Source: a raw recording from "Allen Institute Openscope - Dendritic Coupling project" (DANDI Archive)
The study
Awake head-fixed mice, free to run on a wheel, watch a screen while a dual-beam two-photon mesoscope images two depths of a visual cortical area at once. Mice were habituated to Gabor-patch sequences and natural movies, whose patterns were violated in later sessions. The collection was made to ask whether coupling between apical dendrites and cell bodies depends on how well visual input matches predictions.

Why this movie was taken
One recording of many, not chosen for what it shows; natural movies in their habitual forward direction. Female mouse 647715 (Rbp4-Cre;Camk2a-tTA;Ai93, 148 days old), posteromedial visual area; GCaMP6f in layer 5 pyramidal neurons, brighter when calcium rises. Left: nominal depth 19 um, aimed at apical dendrites. Right: 322 um, aimed at cell bodies. Bright cells can ghost at the same spot in the other panel. Clip 0 to 50.12 s, 160 frames, each averaging 3 raw frames (9.5 Hz), so about 0.31 s apart. Movies: 'flower' 0.7-9.7 s, 'worms' 10.7-19.7 s, 'Touch of Evil' 20.7-29.7 s, 'flower' 30.7-39.7 s and 40.7-49.7 s, blank screen between. Running speed 0 cm/s throughout. Motion-corrected and denoised by the authors; fixed contrast set separately per panel, gamma 0.7; scale not recorded; may be rotated or mirrored.

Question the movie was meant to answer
Which dendritic and somatic structures change brightness, when relative to the movies and blanks, and do the two planes change together?

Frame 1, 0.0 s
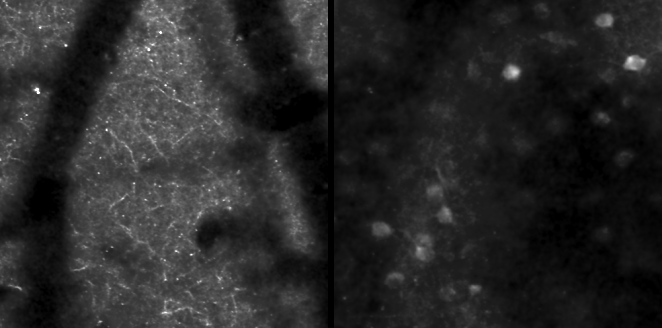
Layer 5 pyramidal neurons, the main output cells of cortex, are being sampled here at two levels. Their cell bodies lie deep, while their apical trunks climb to layer 1 and branch into tufts. From other work, feedforward input arrives largely near the soma and feedback largely on the tuft. Spikes can back-propagate up the trunk, and strong tuft input can trigger dendritic calcium spikes, so the two compartments may act together or separately. The experiment probes that coupling while the mouse sits still and watches familiar movies.

At this moment the screen is blank, 0.7 s before 'flower'. In the superficial plane, thin, often beaded processes and bright puncta, probably tuft branches, spines and some axons, run through a dense, unresolved neuropil. Blood vessels lack GCaMP6f and absorb light, so they cut broad dark bands through it. In the deep plane the labelled somata are sparse. Two are clearly brightest, one with a fine process leaving it, while a dimmer cell forms a ring because GCaMP6f is largely kept out of the nucleus. The bright pair could be firing, or may simply hold more indicator or higher resting calcium; one frame cannot separate these, nor show which dendrites belong to which somata.

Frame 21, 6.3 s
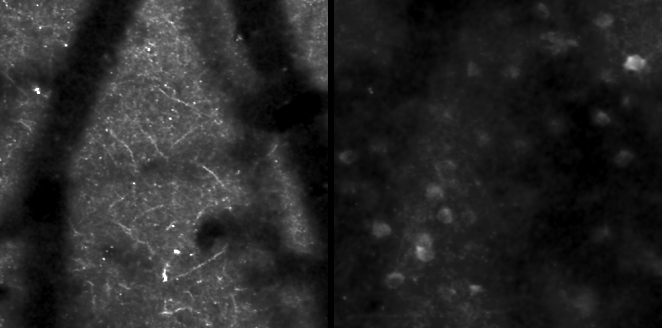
Individual layer 5 neurons are firing at different moments rather than as a population, some of them before 'flower' starts. In the blank, at 0.3-0.6 s, several short layer 1 processes and one blurred soma brighten together, and all fade within about a second. The more central of the two brightest somata is already fading 0.2 s into the movie and is near background by about 4 s, so its calcium rise came during the blank or earlier. The other stays bright throughout, better explained by high indicator or resting calcium, though sustained firing remains possible. Another soma brightens briefly at 2.2 s, 1.5 s into 'flower', as after a short spike burst; a cell at the plane's edge rises at 1.9 s and more strongly at 5.0 s, 4.3 s into the movie.

In the superficial plane, a second set of processes gains calcium late. Two are faintly visible from about 4 s, and at 6.3 s several stand out, one short segment intensely, while the surrounding neuropil does not rise. One blurred, probably out-of-focus soma starts to brighten in the same step. It could be their parent cell sending back-propagating spikes, but one coincidence does not show that, and one presentation cannot show stimulus locking.

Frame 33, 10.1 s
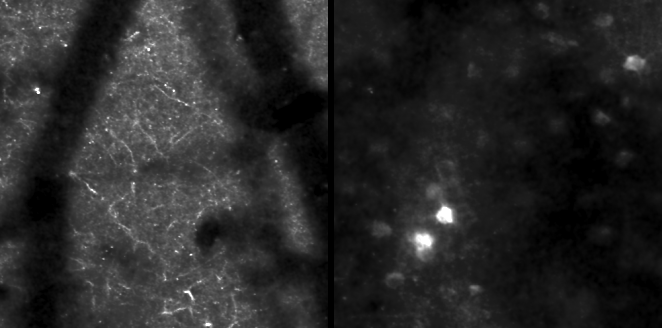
Two neighbouring layer 5 neurons take up calcium almost together around the end of 'flower', probably from spike bursts. Both are dim through 9.5 s, barely raised at 9.8 s and intense by 10.1 s, 0.4 s into the blank; one is the upper cell of a touching pair, whose lower partner stays much dimmer. The fast jump fits GCaMP6f, which rises quickly after spikes and decays more slowly. Most of the rise falls after the movie's end, so it could follow the last scenes, the offset or spontaneous activity. The persistently bright soma barely changes, favouring high baseline fluorescence.

In layer 1, the processes active at 6.3 s mostly decay by 7.6 s. The blurred soma that rose with them peaks at 6.6 s and clears a little more slowly, as a larger compartment would. Others flash separately: two left of the large vessel at 6.6-6.9 s, as two more blurred somata rise, and one short segment at 9.1-9.5 s, before the bright pair. At 10.1 s several thin processes brighten alongside that pair. Back-propagating spikes into their tufts could explain this, but coincidence does not establish that they belong to the same cells.

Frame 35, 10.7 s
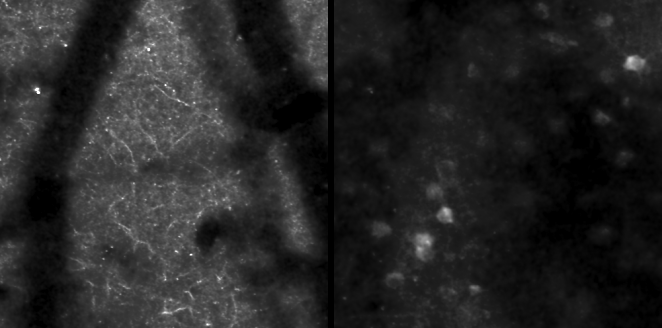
The two layer 5 neurons have stopped or sharply reduced their firing and are clearing calcium. Both somata are already dimmer at 10.4 s and only moderately bright at 10.7 s, a fall over roughly half a second that fits GCaMP6f decay after a brief burst. The lower cell of the touching pair does not fall with its neighbour and is now nearly as bright, so the transient belonged mainly to the upper cell. The whole decline happens during the blank, so it cannot be a response to 'worms', which is only starting.

In layer 1, the beaded segment beside the large vessel fades first, largely by 10.4 s, while the short thick segment near the lower edge fades mostly afterwards. Several long thin branches remain visible, probably from resting fluorescence or slower decay. The overlapping decline in both planes is compatible with back-propagated spikes, but weak evidence: indicator kinetics would make unrelated brief events fade similarly.

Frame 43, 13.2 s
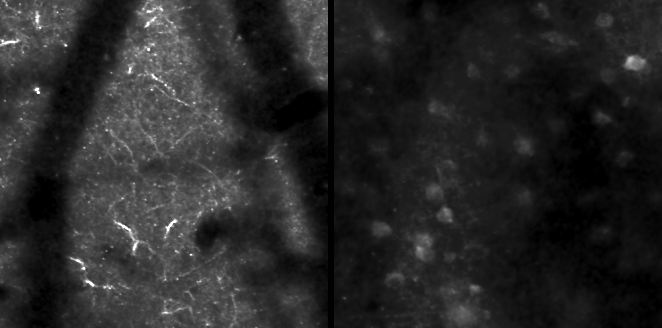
Layer 1 tuft branches load with calcium about 2 s into 'worms', after a quiet start in which the touching pair of layer 5 somata mostly keep dimming. A forked process and a short one beside the small dark vessel, both faintly visible at rest, brighten by 12.9 s and are intense by 13.2 s. Others then join near the lower edge, toward the top and across the large vessel. Their smooth, thick, branching form suggests dendrites. Such wide, near-synchronous activation suggests one neuron's tuft or several co-active neurons. Back-propagating bursts or dendritic calcium spikes could each drive it. The fork does not light evenly: one daughter stays dim, so calcium entry may be branch-specific, or the processes only overlap.

Several layer 5 somata also gain calcium, but more weakly: a blurred, probably out-of-focus one peaks near 12.9 s and fades by 13.2 s, when others become modestly brighter. The planes overlap in time, but no soma can be assigned to these branches.

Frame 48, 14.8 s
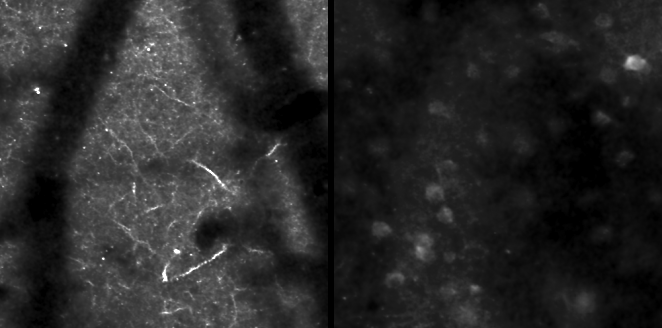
A set of layer 1 dendrites that was active in 'flower' takes up calcium again about 4 s into 'worms', after the first 'worms' group has cleared. The fork and its companions lose most of their signal by 13.6 s and are near rest by 13.9 s, so their drive was brief. All is quiet at 14.2 s. Then a V-shaped pair of processes beside the small dark vessel, a smooth segment above it and another across the large vessel rise together at 14.5 s and further by 14.8 s, when two short segments join. The V and the smooth segment are the structures that lit at 6.3 s, now brighter. A set that repeats as a unit is probably one tuft or a few tightly co-active neurons.

The deep plane repeats too: the blurred soma that rose with this set at 6.3-6.6 s rises with it again, which makes it a good candidate parent, although no trunk is visible. Back-propagating bursts or dendritic calcium spikes could each link them. A second blurred soma, at the deep plane's lower edge, fades with the first group, a single coincidence. The fork's dim daughter stays visible at rest, so lack of indicator does not explain its earlier silence.

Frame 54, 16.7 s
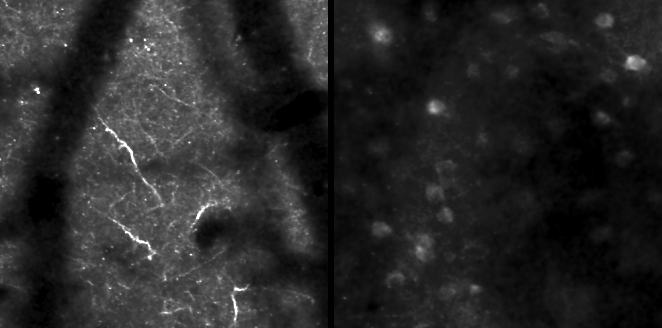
Layer 5 dendrites keep activating in successive groups, so different tufts or branch sets are probably being driven at different moments of 'worms'. The V-shaped pair and its companions clear calcium by 15.4 s, with their blurred soma.

A third group follows about 5 s into the movie: several central processes and one beyond the large vessel light strongly at 15.4-15.8 s. At least four somata rise in the same steps, brightest of all one near the upper edge, so several neurons are co-active and the branches cannot be divided among them.

At 16.7 s two long dendrites, a curved one beside the small vessel and a branched one near the lower edge jump together from near rest. One soma, raised at 16.4 s, becomes bright, and another, active at 15.8 s, brightens again. The first soma's slight lead would suit back-propagating spikes, perhaps boosted by dendritic calcium spikes, but neither soma can be traced to these branches.

One of the long dendrites follows the fork's path, yet it lights the daughter that was silent at 13.2 s and leaves the other dark. The two active stems are also slightly offset, so the fork is more likely two overlapping dendrites than one branch point with a silent arm.

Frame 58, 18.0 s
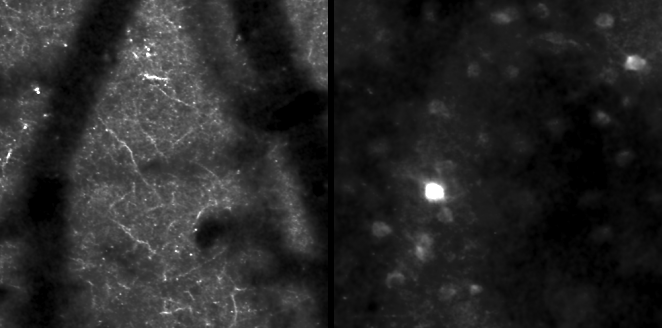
One layer 5 neuron fires an unusually strong burst about 7 s into 'worms'. Its soma is at or slightly below rest until 17.3 s, brightens by 17.7 s and saturates the display at 18.0 s; the small dip just before the rise may be a denoising effect rather than a fall in calcium. Growth over two steps suggests continuing spikes rather than one brief event. Faint processes beside it also become visible, probably proximal dendrites filling with calcium, though out-of-focus glow may contribute. The cell just below barely changes, so the drive is not shared by all neighbours.

In layer 1, the earlier dendrites brighten further until 17.0 s, then clear mostly by 17.7 s. The two somata that were bright with them are already fading at 17.0 s. Dendritic calcium spikes outlasting somatic firing could explain this lag, but so could another parent: a dimmer soma near the upper edge peaks at 17.0 s, together with the dendrites. A different short process near the top then rises at 17.7 s and strengthens by 18.0 s, with processes across the large vessel. They match the strong soma's timing, making them candidate tuft branches, but the connecting trunk is unseen.

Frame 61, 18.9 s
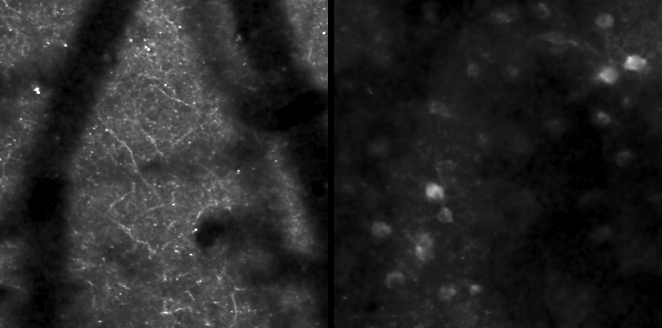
The strongly active layer 5 neuron has stopped or sharply cut its firing and is clearing calcium, still within 'worms'. Its soma loses most of its brightness by 18.6 s and changes little by 18.9 s, remaining well above its near-rest level at 17.3 s. Residual calcium or a few continuing spikes could hold it there.

The layer 1 processes that rose with it clear sooner: the short one near the top and those across the large vessel are back near rest by 18.3 s. That does not rule out a shared cell, because thin dendrites extrude calcium faster than a large soma and this soma began from a far higher signal.

At 18.9 s a different soma, next to the persistently bright one, jumps from near background, so a new neuron has probably just fired a burst. No extended layer 1 branch brightens with it. Its spikes may not have invaded the tuft effectively, or its tuft may lie outside the imaged plane.

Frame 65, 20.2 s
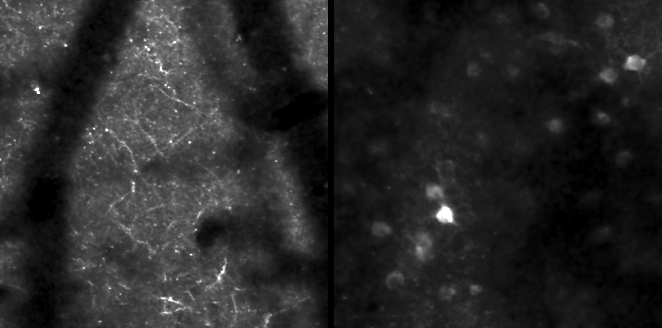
The lower neighbour of the neuron that saturated at 18.0 s fires a strong burst as 'worms' gives way to the blank. A faint ring at 19.5 s, it is bright by 19.9 s and saturated at 20.2 s, while the upper cell keeps fading. The two neighbours thus burst about 2 s apart, suggesting separate drive. By position it is one of the two cells that fired at the end of 'flower' (10.1 s), so it has now burst around two movie endings. Its onset again spans the movie's end (19.7 s), so an offset response is possible but unproven; its partner at 10.1 s, the upper cell of the touching pair, stays flat. A third, blurred soma is bright only at 20.2 s.

Layer 1 branches near the top and below the small dark vessel rise alongside this burst from 19.9 s, and more near the lower edge join by 20.2 s. A short beaded segment left of centre also rises, as it did at 10.1 s. Back-propagating spikes or dendritic calcium spikes fit, without proving shared cells. By contrast, the soma beside the persistently bright one peaks at 19.2 s and decays with no clear layer 1 counterpart, so coupling looks uneven, or its tuft is unsampled.

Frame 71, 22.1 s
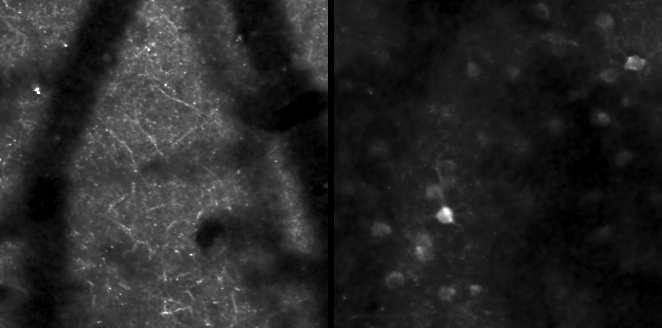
The layer 5 neuron that burst at the end of 'worms' fires a second strong burst around the start of 'Touch of Evil'. It clears most of its calcium by 20.8 s, rises again by 21.1 s, stays saturated from 21.4 to 21.8 s and is falling by 22.1 s. This follows the new movie's onset (20.7 s) closely enough to be a visual response, but a cell already firing repeatedly could do this spontaneously. A thin process running from the soma past its upper neighbour becomes clearer, probably a proximal dendrite filling with calcium. That neighbour does not rebound.

Layer 1 branches near the lower edge and top, prominent with the first burst, mostly clear by 20.8 s and do not reactivate, so they probably belong to another cell. The third soma, which also faded after 20.2 s, is a possible parent. By contrast, the short beaded segment left of centre rises as strongly with this burst as with the last, and a few small spots near it brighten too. The segment also rose when this cell fired at 10.1 s, and it lies away from the soma's matching position. That makes it the better candidate for the cell's tuft, although the trunk is unseen.

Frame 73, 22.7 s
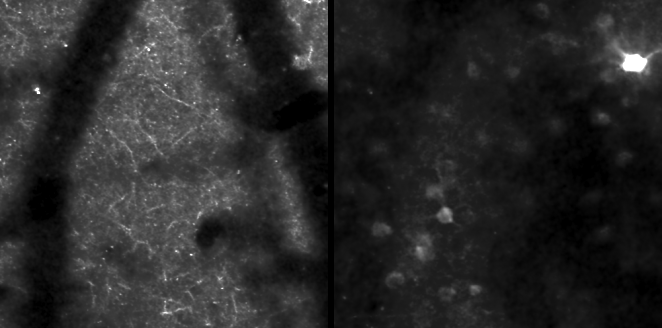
The brightest-at-rest layer 5 neuron, the persistently bright cell of earlier notes, fires a strong burst about 1.7 s into 'Touch of Evil'. Its soma brightens sharply by 22.4 s and saturates the display at 22.7 s, so calcium is still building, probably from continued spiking. Several proximal dendrites become visible, with out-of-focus glow around them. The cell was therefore far from indicator saturation, consistent with its earlier steady signal being mostly baseline. Nearby somata do not follow, and the previous burster keeps clearing calcium, so the two bursts look like separate events.

In layer 1, a small structure beyond the large vessel lights up mainly at 22.7 s. It lies at the soma's matching position and repeats much of the soma's outline, so most of it is probably crosstalk; a thin process running away from it is more likely real, having also lit at 15.8 s without this soma. Thin processes near the top, away from that spot, also brighten modestly. These are better candidates for tuft branches reached by back-propagating spikes, but their parent cell is unproven.

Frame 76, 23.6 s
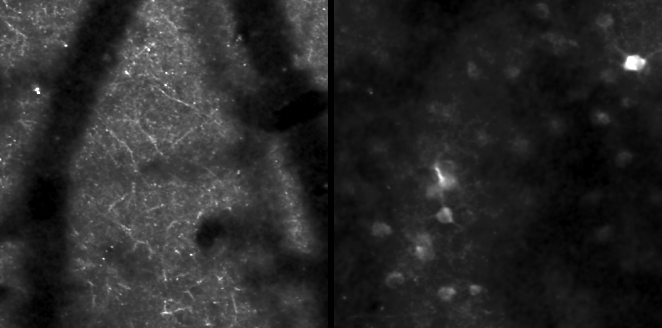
The persistently bright layer 5 neuron is ending its burst and clearing calcium: its proximal dendrites and surrounding glow fade markedly by 23.0 s, while the soma stays close to saturation until about 23.6 s. Faster clearance in thin dendrites, with their high surface-to-volume ratio, would suit this lag, but saturation hides the soma's early decay. The layer 1 structure at the soma's matching position, probably crosstalk, and the thin processes near the top both dim by 23.0 s.

About 2.9 s into 'Touch of Evil', a short thick process and blurred somatic tissue beneath it brighten together at 23.6 s, probably a different neuron bursting with its proximal dendrite in focus. The previous burster just below does not rise, which weakens my earlier assignment of the process in this region to it. A soma near the lower edge also brightens modestly. In layer 1 no long branch responds, but a short segment beside the large vessel brightens sharply in the same step, with a weaker process across the vessel. They could be tuft branches of the bursting cell, reached by back-propagating spikes.

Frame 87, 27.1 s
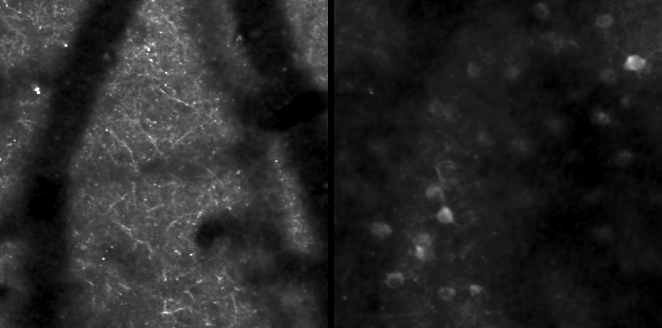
Layer 5 neurons keep bursting in turn during 'Touch of Evil', and some reactivate as a set. The thick process and blurred soma beneath it lose most of their calcium by 24.3 s, then brighten together again at 25.2 s. This supports their being one cell and its proximal dendrite. The soma near the lower edge rises with them again, now strongly, suggesting shared input, though two coincidences prove little.

The cell just below the thick process fires separately: bright by 25.8 s, near saturation at 26.5 s and clearing by 27.1 s. After bursts at 10.1, 20.2 and 21.4 s, this one comes well inside a movie, so pure onset or offset responses describe it poorly.

Layer 1 activity is small but organised. At 24.0 s processes near the top and across the large vessel light up that belonged to the 13.2 s group, and a blurred soma that rose modestly then rises again: a repeated pairing. At 25.2 s the short segment beside the large vessel and the process across it return with the thick-process cell, as at 23.6 s. At 26.5 s the beaded segment and a short process right of it rise weakly with the lower burster. Back-propagating spikes into sampled tufts would explain all three matches.

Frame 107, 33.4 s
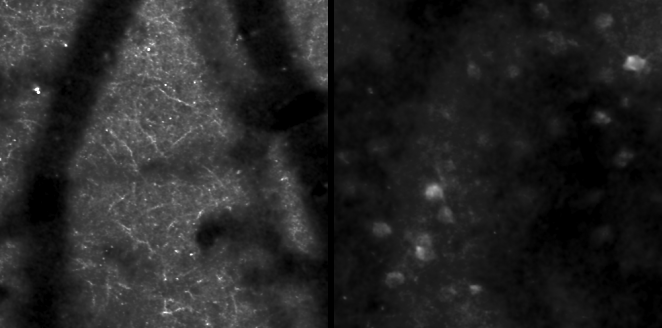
Layer 5 output passes to other neurons around the end of 'Touch of Evil'. A lower ring-shaped soma, dim at 29.3 s, is clearly raised at 29.6 s and saturates at 29.9 s, 0.2 s into the blank. Even its nuclear centre looks filled, as expected when cytoplasmic calcium rises strongly above and below the nucleus. It clears substantially by 31.2 s, as after a burst that soon stopped. Its rise begins at or just before the movie's end, so it need not be an offset response; bursts have now accompanied all three endings, but not in one constant cell.

The earlier burster clears calcium. About 1 s into the repeated 'flower', another soma fires, peaking at 31.8 s. The upper neighbour, which saturated at 18.0 s, then jumps at 33.1 s and is already fading at 33.4 s. Neither burst was seen at the matching time in the first showing, so reliable stimulus locking is unsupported for these cells.

In layer 1, a beaded process curving past the small dark vessel peaks at 29.6 s, just before the ring-shaped soma. Faster clearance in a thin tuft branch, or tuft drive preceding the soma, would fit. The burst at 31.8 s has no clear partner. At 33.1 s a process across the large vessel that lit with the upper neighbour at 18.0 s rises weakly again.

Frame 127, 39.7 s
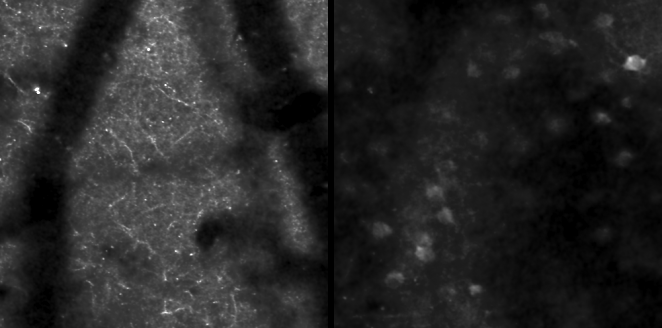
Layer 5 output is sparse through most of the repeated 'flower', with a few cells rising in turn. The upper neighbour's burst ends quickly, its soma near rest by about 34.4 s. A soma below the persistently bright one then fires, rising at 34.7 s, peaking at 35.0 s and staying slightly raised until about 37 s. It is the cell that fired at 2.2 s, so it responds at 1.5 s into one showing and 4.3 s into the next. The edge cell also rises weakly at 35.0 s, 4.3 s into 'flower', exactly the phase of its larger rise in the first showing: a hint of stimulus locking.

In layer 1, a short hooked process and a beaded one, with fainter segments elsewhere, light at 35.0 s. They lie away from the firing soma's matching position, so crosstalk cannot explain them. The dendritic group seen at 6.3 s does not return at its phase.

At 39.1 s a blurred soma and branches near the top rise together, as the same soma and branch did at 20.2 s, which favours that cell as the branch's parent. At 39.4 s the two processes left of the large vessel that lit at 6.6 s return. By 39.7 s proximal dendrites of the persistently bright cell are slightly clearer, but its soma is flat, so renewed spiking is unproven.

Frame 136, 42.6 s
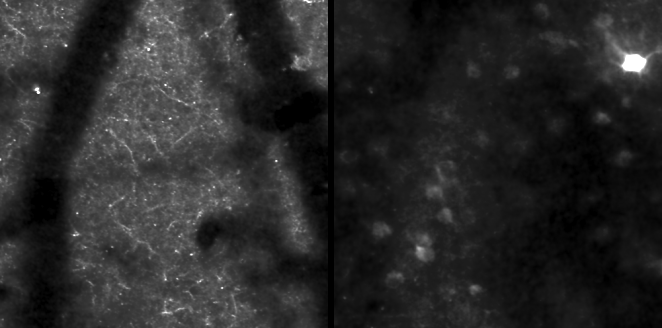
The brightest-at-rest layer 5 neuron fires another strong burst, 1.9 s into the third 'flower'. Its soma is near its usual level at 42.2 s, then saturates by 42.6 s as several proximal dendrites fill with calcium. Its earlier burst came at a similar delay into 'Touch of Evil', but none was seen at this phase of the previous 'flower' showings, so it does not look locked to the scene.

Layer 1 again responds with it. The structure beyond the large vessel reappears at the soma's matching position, now with the soma's outline and dark nuclear centre, so it is almost certainly crosstalk. A thin, branching process near the top, away from that spot, also lights up, more strongly than at 22.7 s; this second pairing strengthens the case for it being this cell's tuft, probably reached by back-propagating spikes.

Earlier, in the blank, the lower cell of the touching pair and a separate soma rise at 40.3 s and fall by 41.0 s, without clear layer 1 partners. The separate soma is the cell that was fading at 0.0 s. The two cells that fired together at 10.1 s stay near rest, so the end of 'flower' does not recruit the same neurons twice.

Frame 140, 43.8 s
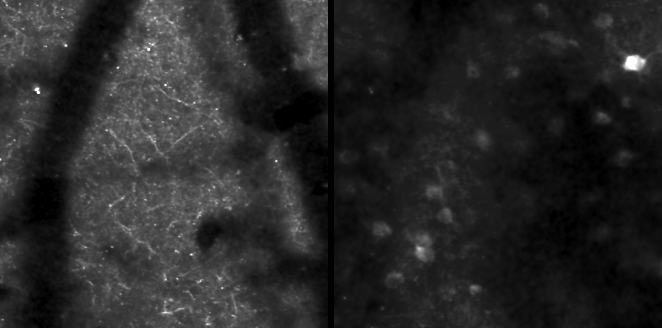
The brightest-at-rest layer 5 neuron has largely stopped bursting and is clearing calcium, while other neurons take over about 2 to 3 s into this 'flower'. Its proximal dendrites fade mostly by 43.2 s, but the soma stays saturated until about 43.5 s and is still very bright at 43.8 s. The thin layer 1 process near the top weakens by 42.9 s. Faster clearance in thin branches fits a shared cell, though saturation hides the soma's true decline. The crosstalk at the soma's matching position lasts longer, as a copy of the soma should.

The thick-process cell fires modestly at 42.9 s, its blurred soma and proximal dendrite rising together for the third time. The process across the large vessel that accompanied it at 25.2 s brightens again, and the short segment beside the vessel rises weakly. This third match makes them good candidates for its tuft.

At 43.8 s a blurred soma nearer the middle of the deep plane rises briefly. No layer 1 branch brightens with it: the two thin processes that meet in a V near its matching position stay at their resting level. Its spikes may not have invaded the tuft, or its tuft is unsampled.

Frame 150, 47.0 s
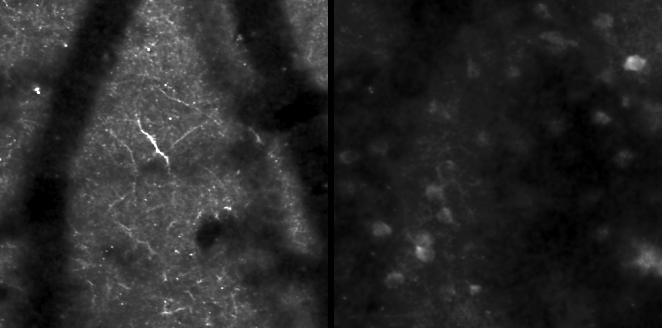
Two adjoining layer 1 dendrites that meet in a V fire one after the other, about 5 to 6 s into this 'flower', so they probably belong to different tufts or to independently driven branches. One limb takes up calcium strongly by 46.0 s, holds it at 46.3 s and is near rest by 46.6 s; the other, quiet until then, is intense at 47.0 s, when two shorter processes have joined. Each event has a deep-plane parallel: a blurred, probably out-of-focus cell at the edge rises and falls with the first limb, and a lower one brightens with the second. Back-propagating spikes or dendritic calcium spikes could link them, but no trunk is visible. The lower blurred cell also rose at 6.6 s, less strongly, without this limb, which tempers that pairing.

Separately, an edge soma fires by 45.4 s, with thin layer 1 processes that clear by 46.0 s. It is the edge cell that rose 4.3 s into the first and second showings, and it now peaks 4.7-5.0 s in. In a recording of this mouse three days later, what appears to be the same cell peaks 4.6-4.9 s into 'flower'. It did not fire clearly in the other movies here, so it is the best evidence of stimulus locking.

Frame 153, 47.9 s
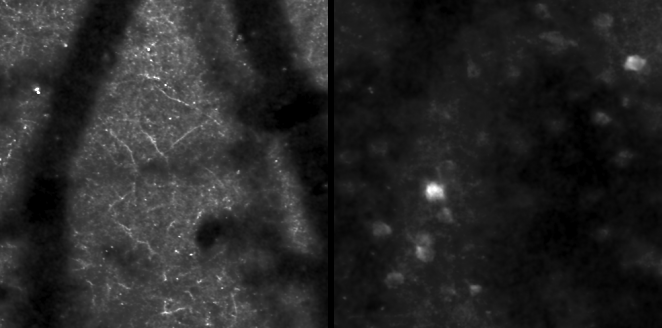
A layer 5 neuron fires a strong burst about 7 s into this 'flower'. Its soma rises slightly by 47.6 s and jumps close to display saturation at 47.9 s, while the cell just below and the touching pair stay flat. By position it is the upper neighbour that burst at 18.0 and 33.1 s. It was silent at this phase of the two earlier showings, so it does not look reliably locked to the scene.

In layer 1, a short process near the top brightens from 47.6 s, with the processes across the large vessel and weaker gains nearby. All lie away from the soma's matching position, so crosstalk is unlikely. The same short process and the same processes across the vessel rose with the 18.0 s burst, and one of them weakly at 33.1 s. This repetition strengthens the case that they are this cell's tuft, reached by back-propagating spikes. Soma and branches start in the same time step, so their order cannot be told.

The intense limb of the V clears mostly by 47.6 s, as the blurred lower cell at the edge fades too. Their shared rise and fall modestly support a link.

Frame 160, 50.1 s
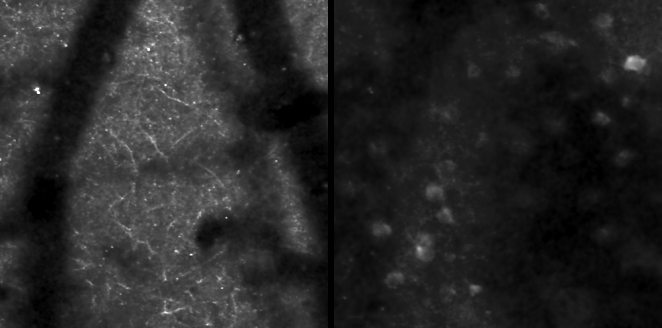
The layer 5 neuron that burst at 47.9 s stops or sharply cuts its firing and clears calcium. Its soma loses much of its brightness by 48.2 s, then declines more slowly and is close to its ring-like resting appearance by 49.2 s, which fits a brief burst. The short layer 1 process near the top fades mostly by 48.5 s, on a similar schedule, while the long one beneath it stays visible at rest. Their shared rise and fall suit back-propagating spikes reaching one tuft, although the link remains untraced.

No soma clearly fires, and no extended dendrite lights up, as 'flower' ends at 49.7 s. The upper cell of the touching pair and the lower neighbour are flat at 50.1 s, the same phase at which both were intense after the first showing. They were also quiet after the second, when two other cells fired. Together this weakens my suggestion of offset drive for them, favouring variable or spontaneous firing. It does not exclude a later rise, because the clip ends too soon.

